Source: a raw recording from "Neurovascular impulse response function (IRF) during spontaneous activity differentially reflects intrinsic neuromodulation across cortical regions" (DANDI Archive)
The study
The authors image the dorsal cortex of awake, head-fixed mice during spontaneous activity and ask how neuronal activity, neuromodulator release and blood signals relate across arousal states.

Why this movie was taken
It is one of many resting-state recordings, not chosen for what it shows, so it may be uneventful. Female Thy1-jRGECO1a mouse with an implanted cannula; window over one hemisphere, anterior up; no stimulus. Left: jRGECO1a, population neuronal calcium. Middle: GRAB-NE, norepinephrine. Right: total haemoglobin (blood volume, from reflectance). All show the same field as change from each pixel's clip median; brighter is more. Black to white: calcium -4.8 to +10.2% dF/F, GRAB -4.6 to +5.2% dF/F, haemoglobin -3.0 to +5.9 uM. The clip is a 54 s excerpt of a 10 Hz recording, 181 frames 0.3 s apart; in the middle and right panels every second frame is interpolated. Pupil diameter (recording median 47% of eye diameter) is about 38-41% until 10 s, 46% at 10-12 s, 54-63% from 12 to 46 s, then 47-50%. Body movement is highest at 12-14 and 32-34 s. Single cells are not resolved; fluorescence was corrected for haemoglobin, but vessel artefacts can remain; motion and bleaching were not corrected in making the clip. Spatial scale not recorded.

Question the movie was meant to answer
How do calcium, norepinephrine and blood volume vary over space and time at rest, and does their relation change with arousal?

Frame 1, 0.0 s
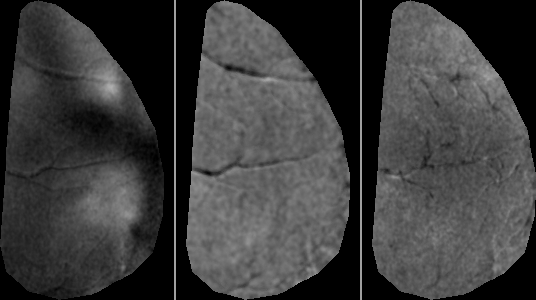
The system is the neurovascular unit of one cortical hemisphere, under the control of the brainstem arousal system. Thy1-jRGECO1a reports calcium in excitatory, largely pyramidal, neurons, summed over cell bodies and neuropil. GRAB-NE reports extracellular norepinephrine, released here by locus coeruleus axons that branch across the whole cortex. Haemoglobin reports blood volume. From other work, arterioles in active somatosensory cortex begin to dilate about 0.6 s after movement starts and widen over the next seconds (PMC7556878), whereas norepinephrine can constrict them, so arousal could change how blood follows neurons. With no stimulus, the recording tests this on spontaneous fluctuations.

The mouse is now in a lower-arousal state, its pupil at about 38–41% of eye diameter against a median of 47%. Even so, the cortex is not silent: neurons are co-active in a compact anterolateral patch and a broader posterolateral one, probably frontal-motor and somatosensory or parietal territory, while most other cortex sits below its median, deepest in a band between them and along the lateral edge. Norepinephrine is nearly uniform and slightly below its median. Blood volume is near its median, with no rise matching the calcium patches. The vessels may not have responded yet, or the patches may be too brief. The thin paired dark and bright lines follow vessels and probably reflect slight brain movement rather than local release or dilation.

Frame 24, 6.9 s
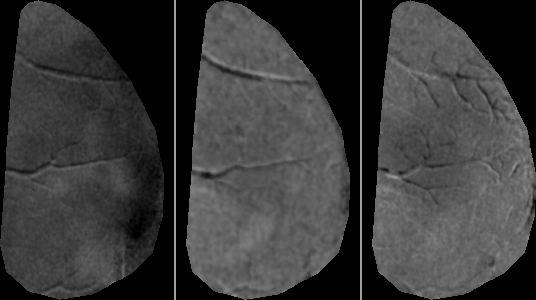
Neuronal co-activity keeps forming and dissolving over about a second or less, while norepinephrine stays low and the pupil stays small. The opening calcium pattern is already rearranged by 0.3 s, and the two patches are gone by about 1 s. Lateral cortex, below its median at first, is then relatively active, falls by 4.5 s, recovers by 5.7 s and is low again now, especially posterolaterally. Other weak patches come and go in posterior cortex, on a field that averages about 1% below its median. This probably reflects recurrent cortical and thalamocortical networks alternating between more and less synchronized firing, as seen in quiet wakefulness or drowsiness in other work; sampling is too sparse to say whether activity travels.

GRAB-NE shows no patches matching the calcium. It averages about 1.3% below its clip median with no trend, so locus coeruleus output is probably low. Its fluctuations from sample to sample, about 0.5%, have no matching change in the other signals and are best not read as release. Blood volume rises by about 1 uM at 1.2 s, falls back by 3.0 s and peaks weakly again near 5.4 s. These swings are diffuse and look more like vasomotion than a response to the first patches. Vessel edges reverse contrast between moments, supporting brain movement.

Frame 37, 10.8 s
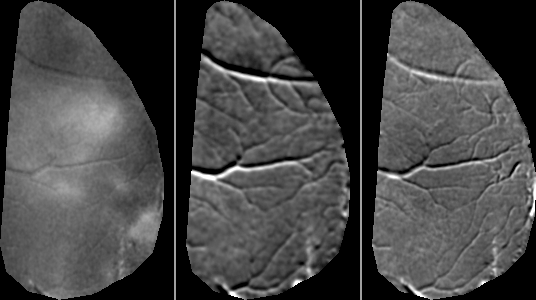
The cortex is leaving quiescence: neurons across much of the hemisphere are recruited together as the pupil begins to dilate (about 46% from 10 s). Before that, population calcium makes one very fast swing. It drops everywhere at 7.8 s, by about 2.5%, jumps by about 4% at 8.1 s, most in medial-central cortex and least at the frontal pole, and is low again by 8.4 s. A down–up transition of slow, synchronized activity is the likeliest cause, as expected when arousal is low. At 0.3 s sampling such rhythms are caught only in fragments, and a recording artefact is not excluded. Widespread co-activation alone therefore does not mark the arousal change. After a weak lateral strip at 9.0 s, activity builds from 10.2 s. By 10.8 s excitatory neurons are active over medial and central cortex, strongest in an anterolateral patch, probably sensorimotor, with smaller foci farther back and at the posterolateral edge. Pre-movement activity, early arousal or another spontaneous burst could each explain this.

GRAB-NE is still low, about 1.3% below its median at 10.8 s after one brief upward sample at 10.2 s; locus coeruleus release may lag or still be small. Its vessel edges reverse between 9.0 and 10.8 s, indicating brain displacement, not release. Blood volume stays near median without matching patches, as expected if dilation follows the latest burst by about a second.

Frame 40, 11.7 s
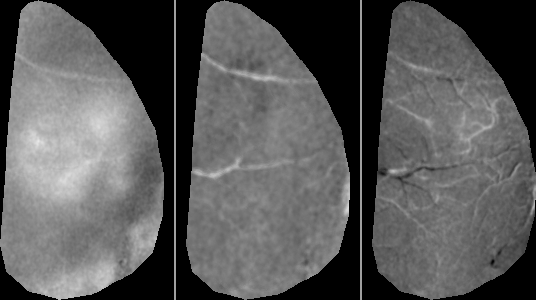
The transition out of quiescence deepens: excitatory neurons across medial and central cortex are now recruited into one broad, strong co-activation, just before the pupil's larger dilation and the strongest body movement begin at 12 s. Recruitment is uneven. The anterolateral patch weakens at 11.1 s and recovers, a small lateral focus appears at 11.4 s, and by 11.7 s a medial focus, a central band and the posterior margin are also active. The frontal pole rises, while a lateral strip stays low. Probably motor preparation and ascending arousal drive act together on recurrent circuits, but the order of events cannot separate them.

GRAB-NE now climbs from its quiet level, about 1.3% below its median, to about its median by 11.4 s, across the whole hemisphere. This is consistent with locus coeruleus axons beginning to release norepinephrine as arousal rises. Vessel edges are weak at this moment and blood volume is rising, so loss of absorbing blood does not explain the gain.

Blood volume rises across the hemisphere by about 1 uM at 11.4 s. Fine anterior branches show single bright lines instead of paired edges, probably arterioles beginning to dilate. Neighbouring vessels darken, so displacement or differing vessel responses remain possible.

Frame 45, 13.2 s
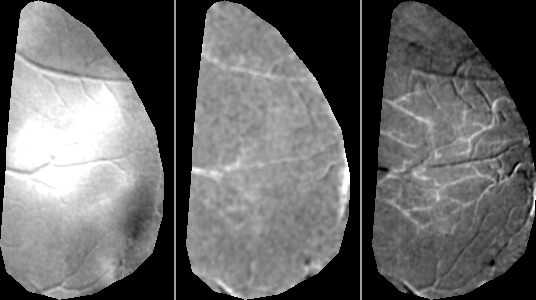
Excitatory neurons move from broad co-activation into the strongest recruitment so far, as the pupil dilates and body movement peaks. It builds from a medial focus at 12.0 s, fills medial and central cortex by 12.6 s, then strengthens anterolaterally by 12.9–13.2 s, where calcium exceeds the display range. This probably combines motor output, sensory feedback from limbs and trunk, and arousal drive onto sensorimotor networks. It is not global: the frontal pole rises less and a posterolateral patch drops. The posterior margin fades by 12.9 s and is rising again at 13.2 s.

GRAB-NE is about 1% above its median at 13.2 s, more than 2% above its quiet level, and the rise is spread over the whole hemisphere. Together with the dilating pupil this fits locus coeruleus release. It is not proof: in a control mouse carrying a norepinephrine-insensitive mutant sensor, the same channel also rose with the pupil, by a similar amount per unit of dilation. The strong vessel edges near 12.6 s reflect movement.

Tissue blood volume first dips, most clearly frontally, where it is about 1 uM below its median at 12.6 s; by 13.2 s branching vessels over the active region brighten. This strengthens the case for arteriolar dilation, plausibly answering activity that began 1–3 s earlier, although paired edges elsewhere show displacement contributes. The frontal dip could reflect constriction or blood redistribution.

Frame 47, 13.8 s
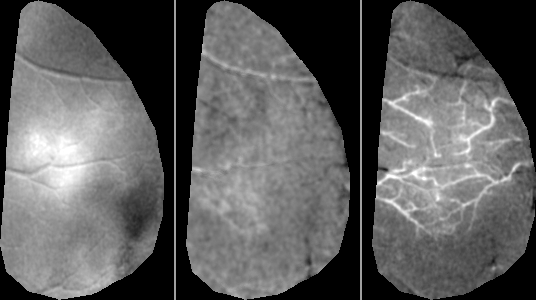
Neurovascular coupling now takes over as the neuronal burst subsides: pial arterioles dilate while excitatory firing falls. Calcium drops first anterolaterally, by 13.5 s, while the posterior margin briefly peaks, then contracts to a medial-central focus by 13.8 s. The frontal pole also falls, and the posterolateral patch stays low. Synaptic depression, inhibition or reduced movement drive could end the burst, though the indicator's decay makes calcium outlast spiking.

Blood volume rises along branching vessels entering from the midline and lateral edge, probably anterior and middle cerebral artery branches. They are now continuous single bright lines, with fewer paired edges, which makes true dilation much likelier than displacement. Tissue between them rises by about 2 uM centrally, while frontal and posterior cortex stay near their medians, so the response broadly matches the territory recruited 1–3 s earlier.

GRAB-NE eases from its 13.2 s value but stays about 1.6% above its quiet level, so any norepinephrine released at the transition has not been cleared. A faint posteromedial increase has a branching texture resembling the dilating vessels. That patch brightens with blood volume throughout this mouse's recordings, so it is residual haemoglobin signal rather than local norepinephrine release.

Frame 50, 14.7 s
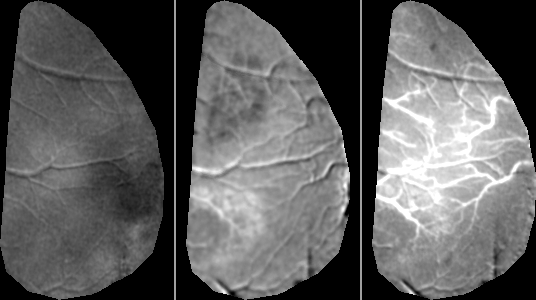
Neuronal activity and blood volume are now out of phase: the excitatory burst has ended while the hyperaemia it probably triggered keeps growing. Calcium fades through 14.1 s, lingers at 14.4 s in a medial-central focus and a weak anterolateral patch, and by 14.7 s is close to its median almost everywhere. Posterolateral neurons stay below theirs, perhaps through inhibition or withdrawn input.

The dilated arterial branches exceed the display range, and tissue between them brightens strongly, so blood is probably filling penetrating arterioles and capillaries. The increase is strongest over the recruited territory, but frontal and posterior cortex also rise above their medians, suggesting a global arousal or systemic component on top of local coupling.

Tissue GRAB-NE stays about 2% above its quiet level although the neuronal burst is over. Norepinephrine, if that is the cause, therefore follows the dilated pupil rather than the burst. Its uneven pattern has a different origin: the posteromedial patch brightens and a mottled anteromedial area darkens as blood volume grows, as both do elsewhere in this mouse, which marks imperfect haemoglobin correction. Paired vessel edges peaking near 14.4 s reflect brain displacement.

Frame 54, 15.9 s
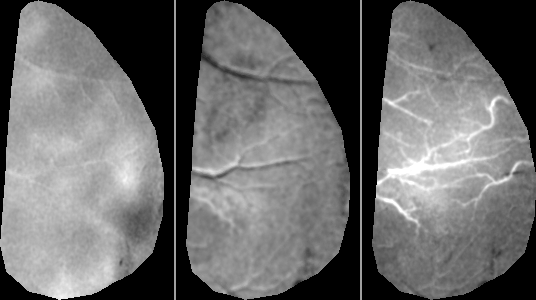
Blood volume completes its response to the movement burst while neurons begin a second, differently distributed recruitment. Haemoglobin peaks near 15.0 s, about 1.8 s after the calcium peak, and is highest where the burst was strongest, consistent with local neurovascular coupling. The rise then recedes from frontal and posterior tissue and narrows to the main arterial branches and medial-central cortex, probably as penetrating vessels drain and arteriolar muscle regains tone.

Calcium rises modestly in central cortex at 15.0 s and eases. At 15.9 s it jumps by more than 3% within one sample and is elevated almost everywhere, now including the frontal pole and posterior margin, with a sharp lateral focus just anterior to the posterolateral patch that stays low. This follows peak movement with the pupil still wide, so sustained arousal drive is plausible, though smaller movements could contribute.

Tissue GRAB-NE fluctuates but stays well above its quiet level, matching the wide pupil. Its posteromedial patch fades with the hyperaemia, confirming that the patch is residual haemoglobin signal. The broad elevation does not fade with the blood, so it is not explained the same way and still fits continued norepinephrine release.

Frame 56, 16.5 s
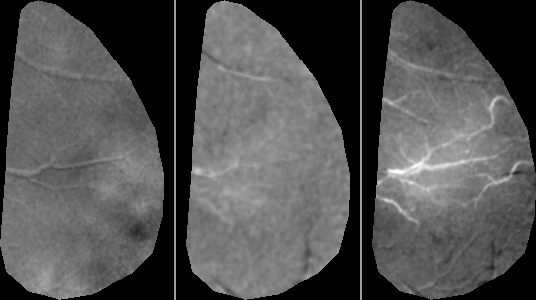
The second recruitment proves brief: excitatory neurons across the hemisphere fall back almost together within 0.3 s, although the pupil stays wide. They settle not at the quiet level but about 1.5% above their median. The lateral focus is largely gone by 16.2 s, when the posterolateral low briefly spreads forward and medially. By 16.5 s that low has shrunk to a small spot, adjoining lateral tissue has partly recovered, and the posterior margin stays mildly active. A short synchronous burst ended by recurrent inhibition or withdrawn input is the likeliest account of the spike, riding on a moderately raised level of activity.

Blood volume still reflects the movement burst. It recedes further frontally and posteriorly, while the arterial branches and medial-central tissue remain raised, probably because arteriolar tone returns slowly. No added rise follows the second burst yet, which the earlier 1.8 s lag would allow.

GRAB-NE becomes more uniform as the blood-linked patches fade, leaving a diffuse level still more than 1.5% above that before 10 s. This even, sustained elevation with a wide pupil is what slow norepinephrine release would produce, though the pupil-linked signal in the mutant-sensor control keeps it from being conclusive.

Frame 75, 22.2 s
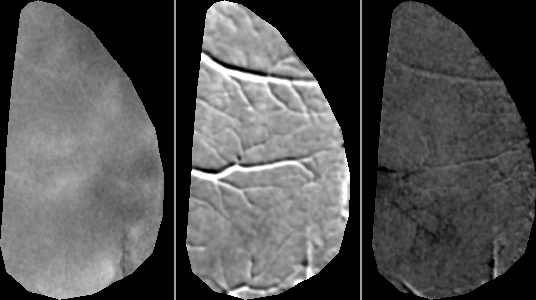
Cortical vessels regain tone while the pupil stays wide, so dilated-pupil arousal does not sustain hyperaemia. Tissue blood volume is near its median by 16.8 s, arterial branches lose theirs over several more seconds, and by 22.2 s tissue lies slightly below its median, most clearly posteriorly. A diffuse rise of about 1 uM at 18.0–18.6 s interrupts the fall. It comes 2–3 s after the second burst and may be its response, though it is spread more evenly than the first.

Neurons drop below their median almost everywhere by 17.4 s. The formerly quiet posterolateral patch then becomes the most active site at 18.3–19.2 s, while the adjoining posterior cortex is suppressed, perhaps through rebound or new sensory input. No matching hyperaemia appears. By 22.2 s calcium is broadly but modestly raised again, too recently to expect dilation.

Tissue GRAB-NE dips to its median near 17.4 s, rises at 20.4 s, falls back and rises again to about 1.3% at 22.2 s, always far above its level before 10 s. Haemoglobin barely changes between 20.4 and 22.2 s, so residual absorption does not explain these swings. Norepinephrine release, with some vasoconstriction, is plausible, but strong vessel edges show brain displacement.

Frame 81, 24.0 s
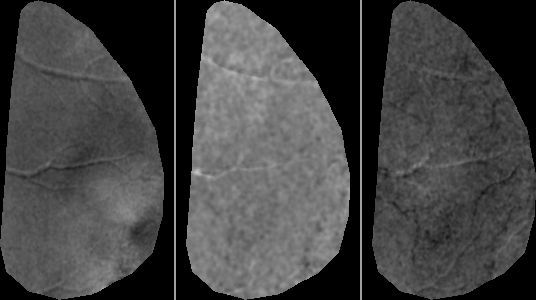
Excitatory activity changes from a broad, modest co-activation into a local sequence along the lateral cortex. The broad state lasts until about 22.8 s, then medial and frontal neurons fall to near or below their median. Meanwhile a lateral strip becomes active at 23.1 s, extends backward along the edge by 23.4 s, and gives way to a posterolateral patch at 23.7–24.0 s. A low moves toward the posterolateral edge ahead of it, and a separate posterior-margin focus fades. This looks like a travelling wave, probably through somatosensory territory by horizontal or thalamocortical connections, though separate areas activated in succession could look the same.

GRAB-NE stays diffusely high at 22.8 s after the vessel edges weaken, so displacement alone does not explain the rise. It then eases toward its median while haemoglobin remains low, consistent with a brief norepinephrine release being cleared.

Blood volume stays below its median, with only a faint relative rise medial-centrally from 23.1 s, perhaps a weak delayed response to the broad activity there.

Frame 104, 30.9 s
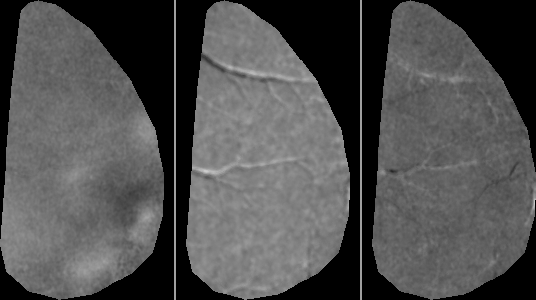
Lateral cortex alternates between two neighbouring populations while the surrounding neurons pass through a quiet spell. Calcium falls across medial and frontal cortex by 25.2 s and stays low through 27.6 s, with the mouse moving least and the pupil easing from 62% to about 55–58%. The posterolateral patch is active at 25.2 and again at 27.6 s with the adjacent edge suppressed; from 28.5 s the edge is active and the patch low. This repeated reversal favours mutual inhibition or alternating input over the travelling wave I proposed at 24.0 s. Broad activity returns by 28.5 s, and the posterior margin joins by 29.7 s.

GRAB-NE sinks over the same spell, from about 0.6% above its median at 25.2 s to about 1% below at 28.8 s, then recovers to above it by 30.6 s. It tracks the lull in movement and pupil, so norepinephrine release probably slackens and resumes. A sharp anteromedial ring at 25.2 s, gone by 26.4 s, is separate. It lies where this mouse's GRAB signal always moves against blood volume, so it is faulty haemoglobin correction.

Blood volume, 1.4 uM below its median at 25.2 s, rebounds to 1.1 uM above by 27.0 s, especially along posterolateral branches, plausibly in part a delayed response to the patch. The rise spans the hemisphere as GRAB-NE falls, so vasomotion or relaxing constriction probably contributes. By 30.9 s it nears its median.

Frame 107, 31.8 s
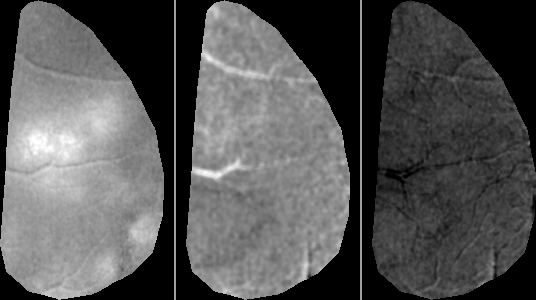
Excitatory neurons begin a second strong recruitment just before the next movement peak (32–34 s), from an already wide pupil. Broad central and anterolateral activity rises at 31.5 s, then by 31.8 s intensifies into paired medial foci and an anterolateral patch, while the frontal pole rises less. This resembles the 12.0–13.2 s burst and favours a movement-related sensorimotor pattern; preparation or small early movements could drive it. Posterolaterally, the edge focus and neighbouring patch are briefly active together at 31.5 s, so the mutual inhibition proposed at 30.9 s is not strict.

Blood volume falls across the hemisphere by 31.8 s, by about 1.3 uM, repeating the earlier pre-hyperaemic dip. Dilation from this burst would be expected later. The drop's speed suggests a body-wide pressure change or brain displacement as much as arteriolar constriction.

Tissue GRAB-NE rises anteriorly but not posteromedially. That is how this mouse's uncorrected haemoglobin signal behaves when blood volume falls, and the medial vessel brightens where haemoglobin darkens, so no added norepinephrine surge is established. Across most of the hemisphere GRAB-NE simply remains above its quiet level, with the pupil wide.

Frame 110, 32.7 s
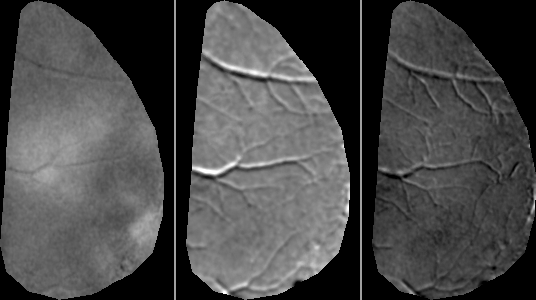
The excitatory burst subsides as the movement period opens, though movement is known only as two-second averages, so the burst could mark preparation, onset or an early movement. The medial and anterolateral foci weaken within 0.3 s, and a lateral band drops below its median by 32.1–32.4 s. By 32.7 s medial-central cortex stays modestly active, with a small focus behind the medial vessel, while posterior neurons have fallen. The posterolateral edge remains active as its neighbouring patch fades. Recurrent inhibition or a change in sensory input could produce this; unlike the 12.0–13.2 s burst, activity does not keep building.

Tissue GRAB-NE eases slightly rather than rising, while staying about 1.5% above its level before 10 s. Movement onset therefore brings no visible extra norepinephrine at this moment, perhaps because the arousal level was already high.

Blood volume begins to recover, chiefly in medial-central cortex, where neurons were most active about 1 s earlier; the surrounding tissue stays low, especially posteromedially. This is an early sign of local dilation, although the whole hemisphere is still below its median. Branches sharpen together in GRAB-NE and haemoglobin, many with paired edges, so displacement accounts for the vessel outlines.

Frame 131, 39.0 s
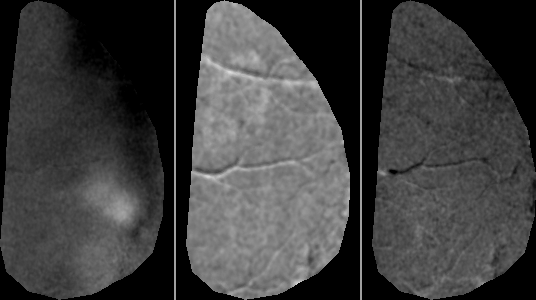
Cortical neurons shift from a second movement-related burst to deep anterolateral quiet while the pupil stays wide. Medial-central calcium surges again at 34.2–34.5 s, about as strongly as at 31.8 s, joined by the posterior margin, so recruitment continues through the movement period. By 36.0 s calcium flattens. Anterolateral neurons then fall, and by 39.0 s some lie below the display floor, while the posterolateral patch is strongly active beside a suppressed edge. Since 36.9 s patch and edge have alternated again, suggesting inhibition or switching input.

A local hyperaemia does follow the bursts: medial-central tissue rises to about 0.8 uM above its surroundings at 35.4 s, about 1 s after the surge, in a pattern matching it. It is hidden because blood volume across the hemisphere is about 1 uM below its median, with dark vessel branches at 34.8–36.0 s. Local coupling therefore persists, on top of a hemisphere-wide fall caused by constriction or a systemic change. Blood volume briefly reaches its median at 38.4 s.

Tissue GRAB-NE climbs slowly from about 0.3% at 33.0 s to 1.8% at 37.8 s, then drops within 0.6 s. The slow climb with low blood volume fits norepinephrine-driven constriction, but the mutant-sensor control shows that pupil-linked changes need not be norepinephrine. The anteromedial ring returns, strongest at 37.8 s, again with low blood volume, and reflects faulty haemoglobin correction.

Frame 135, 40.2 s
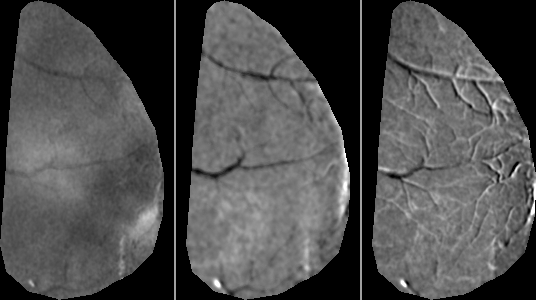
The deep anterolateral quiet ends abruptly, and excitatory activity is redistributed across the hemisphere within about a second. Anterolateral calcium recovers by 39.3 s as the posterolateral patch fades. A posterior focus follows at 39.6 s, then broader medial-central activity by 40.2 s. Posterolaterally, the former patch is now low and the edge active, another reversal consistent with inhibition or switching input. Part of the edge brightness may be displacement, because a nearby streak and a posterior-margin spot appear in all three signals.

Tissue blood volume swings from about 0.9 uM below its median at 39.6 s to about 0.9 uM above it at 40.2 s, across the whole hemisphere and before the new medial activity could have dilated vessels. A systemic change or relaxing constriction is likelier than local coupling. The many paired vessel edges at 39.6–40.2 s show displacement, so individual branches are not evidence of dilation.

The anteromedial GRAB-NE ring is strongest at 39.6 s, when blood volume is low, and is gone by 40.2 s as blood volume rises, confirming faulty haemoglobin correction there. The wider GRAB-NE signal jumps up by about 1.4% and down by almost 2% within 0.6 s each. The sensor reports clearance much more slowly in brain slices (PMC10272411), so so quick a fall is probably blood, movement or recording noise rather than norepinephrine.

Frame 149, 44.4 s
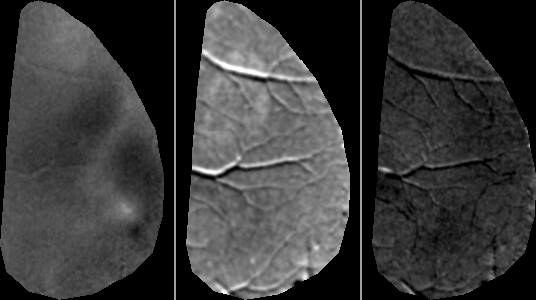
Neurons complete a brief broad burst and fall back to a posterolateral focus, while hemisphere-wide loss of blood volume outweighs a small local hyperaemia. Medial-central calcium strengthens by 40.8 s, spreads anterolaterally by 41.7 s and evens out by 42.9 s. By 44.4 s two separate anterolateral and lateral lows border a weak strip leading to the compact patch, with a small suppressed spot behind it, consistent with local inhibition or switching input.

Blood volume is about 1.3 uM above its median at 40.8 s, falls below it by 42.6 s and reaches 1.4 uM below at 44.4 s. Medial-central tissue stays about 0.5 uM higher than its surroundings through 43.8 s, in a pattern resembling the burst, so local dilation probably follows the neurons within a hemisphere-wide constriction or systemic drop.

GRAB-NE rises diffusely from 41.4 to 43.8 s, then falls back everywhere by 44.4 s. Norepinephrine-driven constriction is plausible. Residual absorption could brighten GRAB-NE as blood leaves, but GRAB-NE stays high at 43.8 s as blood partly recovers, and falls as blood falls again, which absorption alone does not explain. That last fall takes only 0.6 s, too quick for norepinephrine clearance alone. The sharp vessel edges at 44.4 s reflect displacement.

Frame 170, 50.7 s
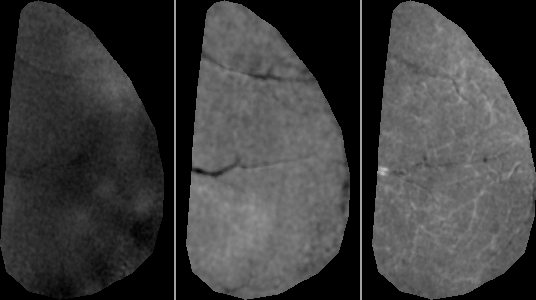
Neurons quieten and GRAB-NE declines as arousal wanes, while blood volume swings up and down without following local firing. The pupil narrows to 47–50% after 46 s. Blood volume is at its lowest, 1.7 uM below its median, at 45.0 s, above it by 46.2 s, low again at 47.4–49.8 s and high by 50.7 s. Many fine branches are then single bright lines, favouring dilation. The last rise spans the hemisphere without a preceding broad burst, suggesting vasomotion, a systemic change or relaxing constriction.

Population calcium dips everywhere at 45.3–45.6 s, to about 3% below its median, recovers by 46.5 s and ends low. Posterolaterally, the spot suppressed at 44.4 s is active at 46.5 s and suppressed again at 48.6 s beside a strong patch, so this local switching does not require a wide pupil. At 49.2 s a single bright focus flashes on the lateral edge, more than 5% above its median, and is gone by 49.8 s.

GRAB-NE, high at 45.0 s, fluctuates around a falling mean, so that over 46–50.7 s it averages below its median, as the narrowing pupil would predict if norepinephrine release declines. Falling norepinephrine could release constriction, but the quick swings also fit imperfect haemoglobin correction or movement. The faint posteromedial GRAB-NE patch again accompanies raised blood volume and is contamination.

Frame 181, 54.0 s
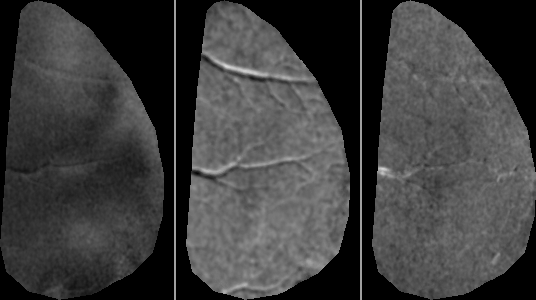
Cortical neurons end the clip in low average activity broken by brief lateral bursts, so a narrower pupil has not silenced local circuits. An arc of lateral calcium, beside a suppressed posterolateral spot, appears at 51.3 s and collapses by 51.9 s. Lateral neurons and the posterior margin are low at 52.8 s. A compact lateral patch returns at 53.4 s and is replaced by a low at 54.0 s, while frontal and posterior neurons recover modestly. Recurrent inhibition or switching input could produce this.

Blood volume eases by 51.6 s, rises again at 52.8 s and falls to about its median by 54.0 s. The rise follows the lateral arc by 1.5 s but spans the hemisphere, favouring vasomotion or a systemic change over local coupling. Paired vessel edges at 53.4 s reflect displacement.

GRAB-NE averages about 1% below its median from 51 s, close to its level in the opening quiet period, as if norepinephrine has largely been cleared with the fall in arousal. The posteromedial patch returns with blood volume at 52.8 s and is contamination. Across this clip GRAB-NE follows pupil size far better than it follows blood volume. Local blood volume follows local calcium by about 1–2 s around each medial burst, whereas hemisphere-wide blood volume does not. One excerpt cannot attribute that difference to arousal or norepinephrine.

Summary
Excitatory neurons, locus coeruleus axons releasing norepinephrine, and cortical vessels form one neurovascular system in this hemisphere. While the pupil was small (to 10 s), calcium patches formed and dissolved within about a second, GRAB-NE lay about 1.3% below its median, and blood volume fluctuated by about 1 uM. As the pupil widened and the mouse moved, neurons across medial, central and anterolateral cortex were recruited together (10.2–13.2 s). GRAB-NE rose across the whole hemisphere by about 2% (10.8–13.2 s). Arterial branches then filled, and blood volume peaked near 15.0 s, about 1.8 s after calcium, probably through activity-driven arteriolar dilation.

With the pupil wide (to 46 s), GRAB-NE averaged about 0.5% above its median, dipping in the lull at 26–29 s and highest near 22.8 and 37–38 s. Blood volume was not sustained, falling below its median by 22.2 s. Later medial bursts (31.8, 34.5, 41.4 s) were followed by small local rises in blood volume, hidden by hemisphere-wide falls. After the pupil narrowed, GRAB-NE and calcium sank, blood volume swung hemisphere-wide, and brief lateral calcium patches continued to 54.0 s.

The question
Partly answered. Calcium varies fastest and most locally (0.0, 39.0 s). GRAB-NE is mostly uniform and slow, and in two-second averages it follows the pupil (r about 0.8). Norepinephrine release fits this, but in another mouse a mutant, norepinephrine-insensitive sensor followed the pupil with a similar slope, and widefield GRAB-NE has resembled plain GFP in other work (PMC12119086). The fixed anteromedial ring and posteromedial patch are haemoglobin residue. Blood volume has two parts. Relative to its surroundings, medial-central blood volume follows local calcium by 1–2 s (13–15, 34.5–35.4 s). The hemisphere-wide part does not follow calcium consistently and is often low when GRAB-NE is high, which fits norepinephrine-driven constriction but also a systemic change or imperfect correction. Whether arousal changes the relation is not settled: there was only one arousal cycle, and movement differed within it.

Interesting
1. Posterolateral neurons and the adjacent edge often reverse activity (23.7–30.9, 36.9–40.2 s), and local reversals persist as the pupil narrows (46.5–48.6 s). This could be mutual inhibition or alternating whisker or other sensory input. The pattern is fairly certain, though not strict (both active at 31.5 s); the cause is unknown. Test: whisker video, sensory mapping, and silencing one site.

2. Two movement-related bursts seemed to have different vascular outcomes (15.0 s versus 35.4 s), yet the second local rise is about what the first predicts from its calcium. The difference may lie in hemisphere-wide tone, already low and falling under sustained arousal. Moderate confidence for the local match, low for the cause. Test: fixed optogenetic bursts at different pupil sizes, with and without adrenergic blockers.

3. Blood volume dipped during both bursts (about 12.6 s, frontally; 31.8 s, across the hemisphere). Early constriction, a body-wide pressure change or displacement could each explain it. The dips are moderately sure, their cause is not. Test: arteriole diameter by two-photon imaging with blood pressure, aligned to many movement onsets.

